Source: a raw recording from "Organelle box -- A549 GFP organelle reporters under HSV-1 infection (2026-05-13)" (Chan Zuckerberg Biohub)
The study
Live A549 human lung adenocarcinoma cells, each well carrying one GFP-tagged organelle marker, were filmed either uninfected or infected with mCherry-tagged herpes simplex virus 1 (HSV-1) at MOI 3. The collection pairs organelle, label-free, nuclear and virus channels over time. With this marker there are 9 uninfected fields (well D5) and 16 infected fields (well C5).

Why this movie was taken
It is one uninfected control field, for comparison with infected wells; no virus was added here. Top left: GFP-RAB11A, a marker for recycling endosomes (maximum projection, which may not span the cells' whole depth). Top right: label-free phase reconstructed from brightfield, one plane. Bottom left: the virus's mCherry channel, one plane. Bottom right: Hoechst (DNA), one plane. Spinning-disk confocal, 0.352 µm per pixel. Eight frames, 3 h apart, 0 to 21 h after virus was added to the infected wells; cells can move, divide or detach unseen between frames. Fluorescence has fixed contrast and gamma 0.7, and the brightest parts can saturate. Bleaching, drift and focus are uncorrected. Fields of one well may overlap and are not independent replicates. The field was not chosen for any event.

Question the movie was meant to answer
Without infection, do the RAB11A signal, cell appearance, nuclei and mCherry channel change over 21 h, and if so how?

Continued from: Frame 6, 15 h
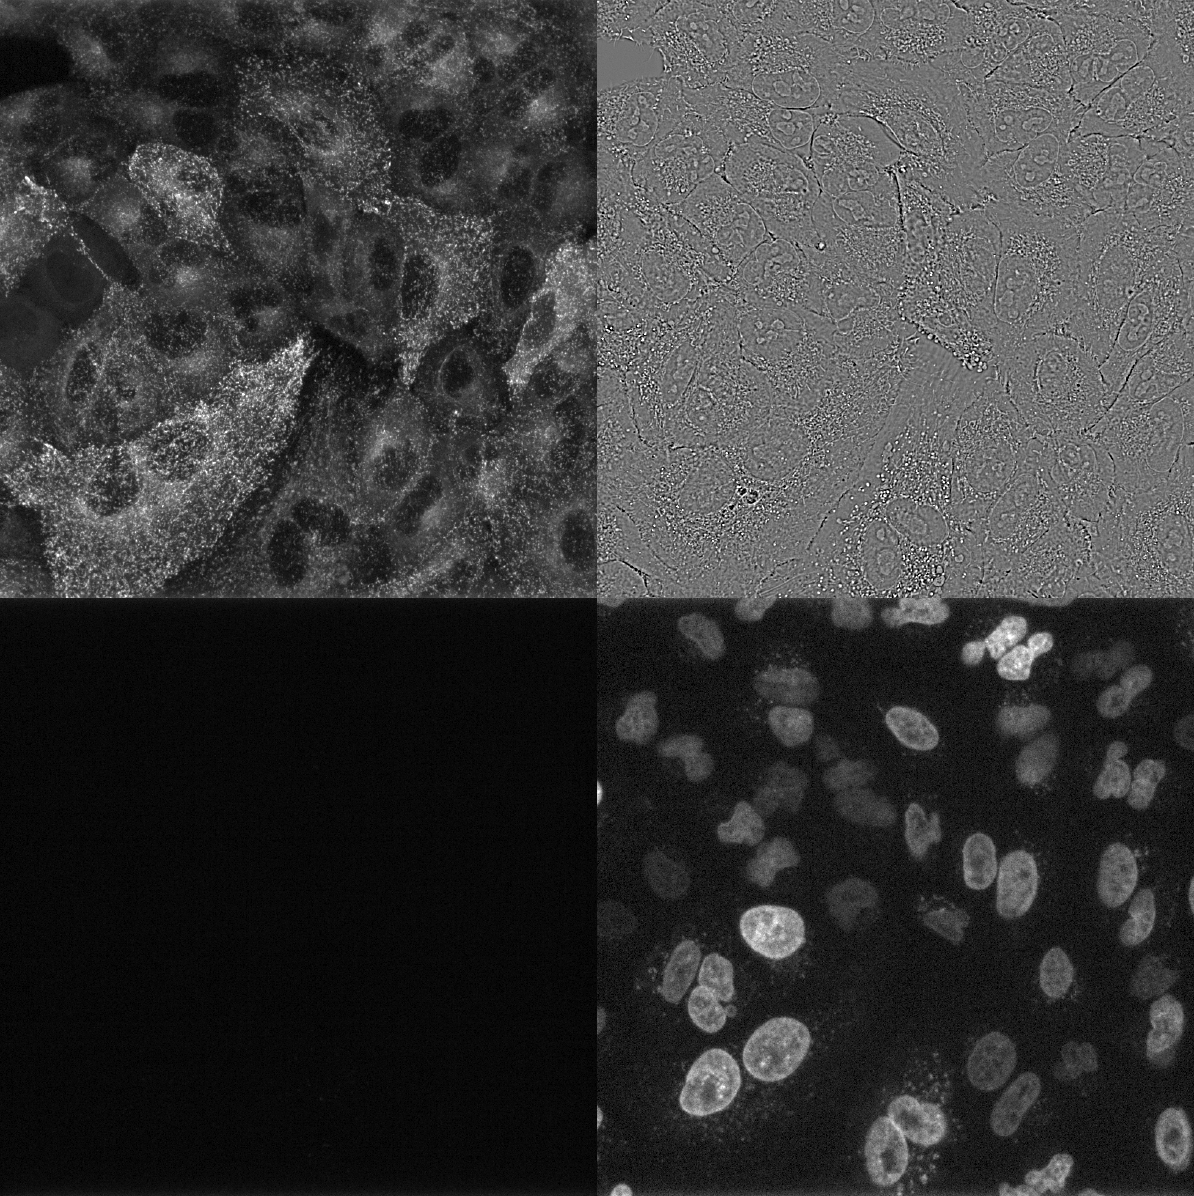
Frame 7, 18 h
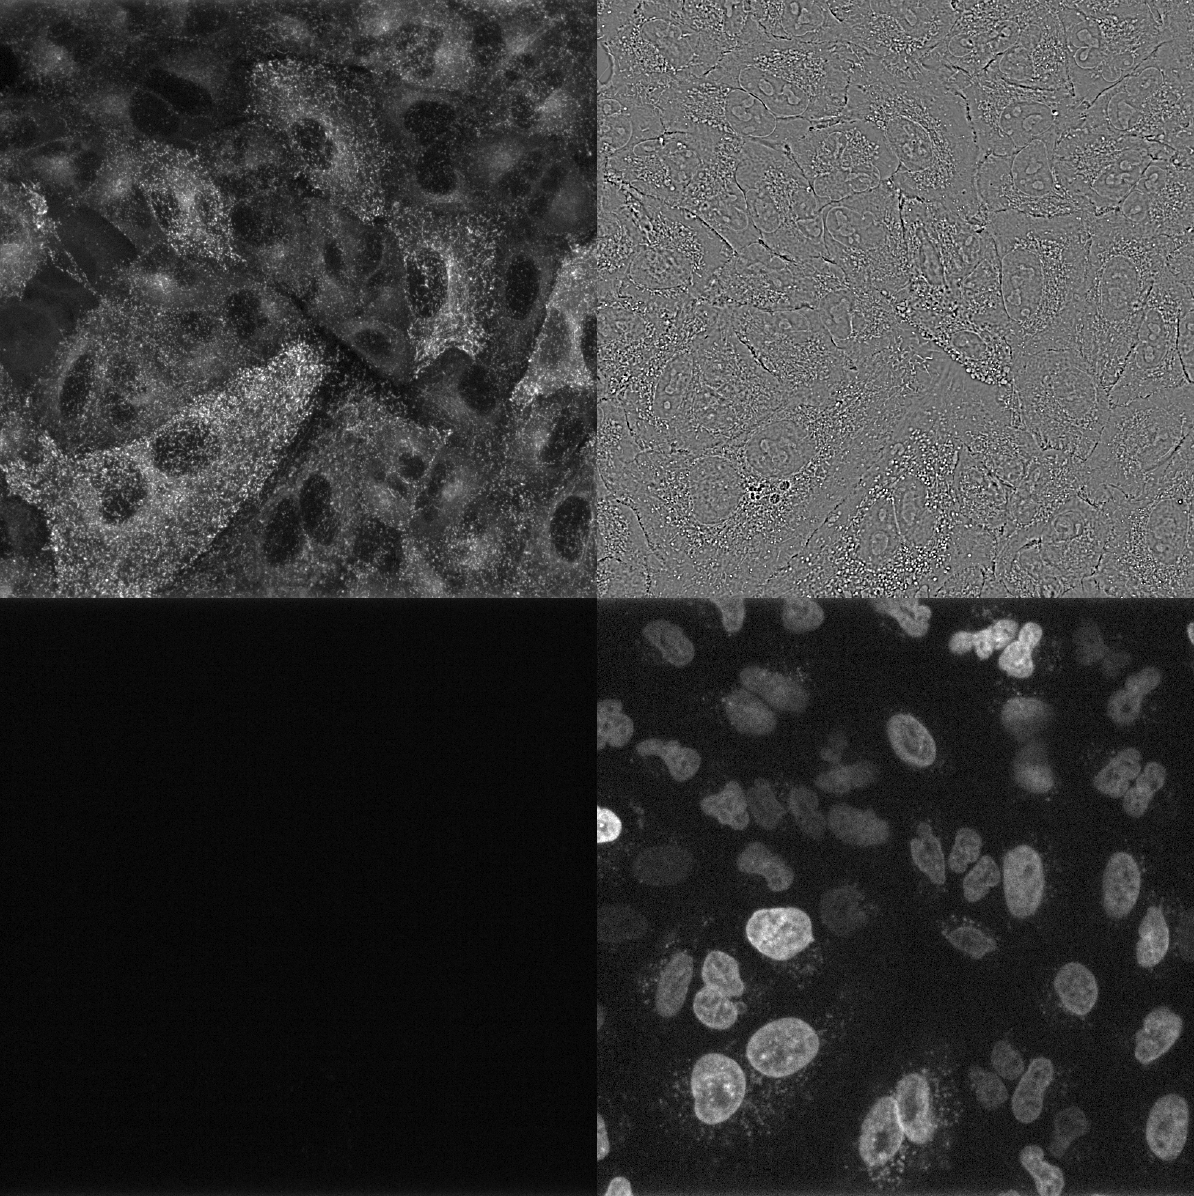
The uninfected sheet is still proliferating while it packs the last open space. Three nuclei seen at 15 h now have smaller paired bodies at or near their positions: one in the right-centre, one below it and a dim one at upper centre. The first two are best explained by mitosis completed unseen within 3 h. The dim pair belongs to a bright, puncta-rich cell, with one nucleus on each side of its RAB11A hub and no border visible between them. Its nucleus was already blurred and lobed at 15 h, so it may have split earlier, and cytokinesis is unproven.

Cells beside the corner gap have moved roughly 10 µm toward it and nearly closed it: about 90 µm² of bare space remains at the field edge, against about 400 µm² at 15 h. The giant cell's nuclei barely shifted, so this is migration rather than stage drift. The two lobed daughters of the brightest nucleus remain side by side, further weakening early-G1 reshaping as the cause of their shape.

The granular cell persists, narrow and low in RAB11A, still attached. Granules and Hoechst specks around the lower binucleate cell also persist, making a brief focus change less likely. The RAB11A-bright cell with the dim pair has spread its puncta more widely with little loss of overall signal, probably through flattening. RAB11A remains punctate and mCherry dark.

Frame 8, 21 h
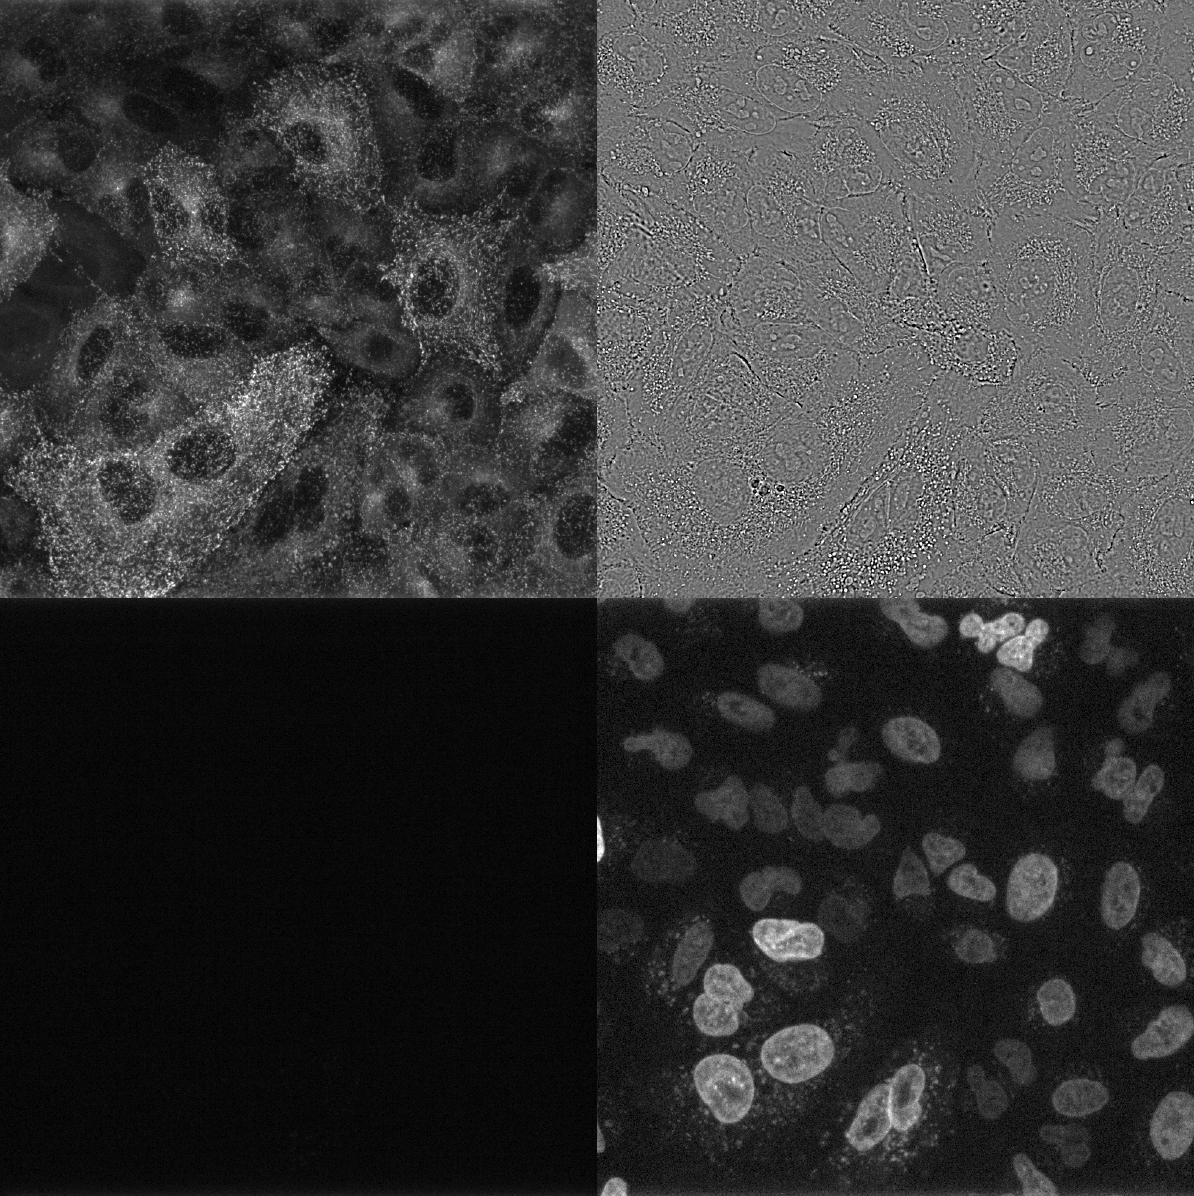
The uninfected sheet is now fully confluent in this field and rearranging more than dividing. The last sliver of the corner gap has closed and no condensed mitotic figure is visible. The right-centre daughters have moved slightly and become smoother, consistent with G1. A dim upper-left pair whose nuclei touched at 18 h now lies clearly apart, about 18 µm between centres. These are the sisters of the anaphase seen at 9 h, both low in RAB11A and with smooth oval nuclei, so at least one division here ended in two regular cells. The two lobed daughters of the brightest nucleus keep their lobes and satellites, so that abnormality lasts at least 9 h.

The bright right-centre cell has pulled its margin into puncta-studded spikes around a rounder nucleus, probably by local retraction between attachments. The bright upper-centre cell, broadly spread at 18 h, looks more compact, with RAB11A concentrated around its nucleus and its overall signal little changed, so this is redistribution rather than new protein. A bright nucleus near the giant cell has become creased, perhaps by crowding.

The granular cell's nucleus is rounder, and it remains attached. Hoechst specks are more conspicuous around several cells, possibly from accumulating dye. Over 21 h RAB11A stayed punctate and mCherry dark, while division, crowding and nuclear irregularity altered the sheet without virus.

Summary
RAB11A directs recycling endosomes that return receptors and adhesion proteins to the cell surface. In these uninfected A549 cells, GFP-RAB11A stayed punctate and excluded from nuclei, often with juxtanuclear concentrations that are probably recycling hubs. Brightness varied between cells throughout, most likely through unequal expression.

The sheet meanwhile divided and filled its open space. A low-expressing cell rounded up at 3 h and had two nuclei by 6 h; a granular cell with ragged chromatin at 3 h probably also gave two daughters. Another cell reached late anaphase or telophase at 9 h and left two regular sister cells, traced to 21 h. By 12 h nuclear pairs and clusters had replaced several single nuclei. A cell that was rounded at 12 h kept mottled RAB11A, so its endosomes probably did not fully lose the label in mitosis; by 15 h it had flattened, with a probable sister nearby. A cell with two nuclei since 0 h looked prophase-like at 12 h, its RAB11A gathered between the nuclei, and was replaced by two cells by 15 h. Two other binucleate cells, one very large and rich in puncta, persisted without visible division. Cells closed the right-hand gap by 15 h and the corner gap between 18 and 21 h, probably mainly by spreading and migration. At 21 h cells were still changing shape, with no condensed mitotic figure visible.

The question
The movie answers most of it for this field. RAB11A remained punctate in all frames: puncta per cell area fell only about 8%, while mean GFP in cell-covered area fell about 29%. Two other uninfected fields lost 25 and 27% and one infected field 29%, so this slow dimming, perhaps bleaching or thinning of crowded cells, is not a sign of infection. RAB11A distribution shifted as individual cells spread, compacted, retracted or divided. Cell appearance changed clearly: cells covered about 86% of the field at 0 h and over 99% by 18 to 21 h, whereas cover in the infected field fell from about 80% to 44%. Nuclei rose from about 40 to between 50 and 60 by an approximate automated count, most sharply between 9 and 12 h, and were often smaller or lobed, although some were already lobed at 0 h. Nuclear Hoechst dimmed by about a third. mCherry stayed at background in every frame, while in the infected field it rose from about 6 h to several times background. Thus rounding, crowding and nuclear irregularity are not by themselves evidence of infection. Lobed nuclei and gap closure recur in the other uninfected fields, but these come from one well and are not independent replicates.

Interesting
The brightest nucleus divided between 9 and 12 h into two abutting daughter cells, each with a lobed nucleus and at least one with a satellite, and both stayed lobed to 21 h. Division and persistence are clear; missegregation is a moderately likely cause. Strong illumination disturbs mitosis in other human cells (PMC10620154), but some nuclei were lobed at 0 h, here and in other uninfected fields, so imaging during the movie cannot be the sole cause. Film H2B-labelled cells every few minutes, with and without Hoechst illumination, and stain lamin and centromeres.

Of three cells with paired nuclei at 0 h, one probably divided between 12 and 15 h, while the giant and the lower cell kept two nuclei for 21 h. Binucleation alone therefore did not block mitosis; arrest after failed cytokinesis or simply a long cycle could explain the other two. I am confident of persistence, less so of prophase, and not of arrest. Track them for several days, then measure DNA content, EdU uptake, p21 and centrosome number.

Hoechst-positive specks outside nuclei rose about fourfold over 21 h, clearest around the lower binucleate cell alongside prominent phase granules, and rose three- to fivefold or more in two other uninfected fields, so this is not peculiar to one cell. Dye accumulation in lysosomes is plausible, but mitochondrial DNA or focus could contribute; confidence in the cause is low. Test with lysosomal and mitochondrial markers, z-stacks, and Hoechst added only at the end.

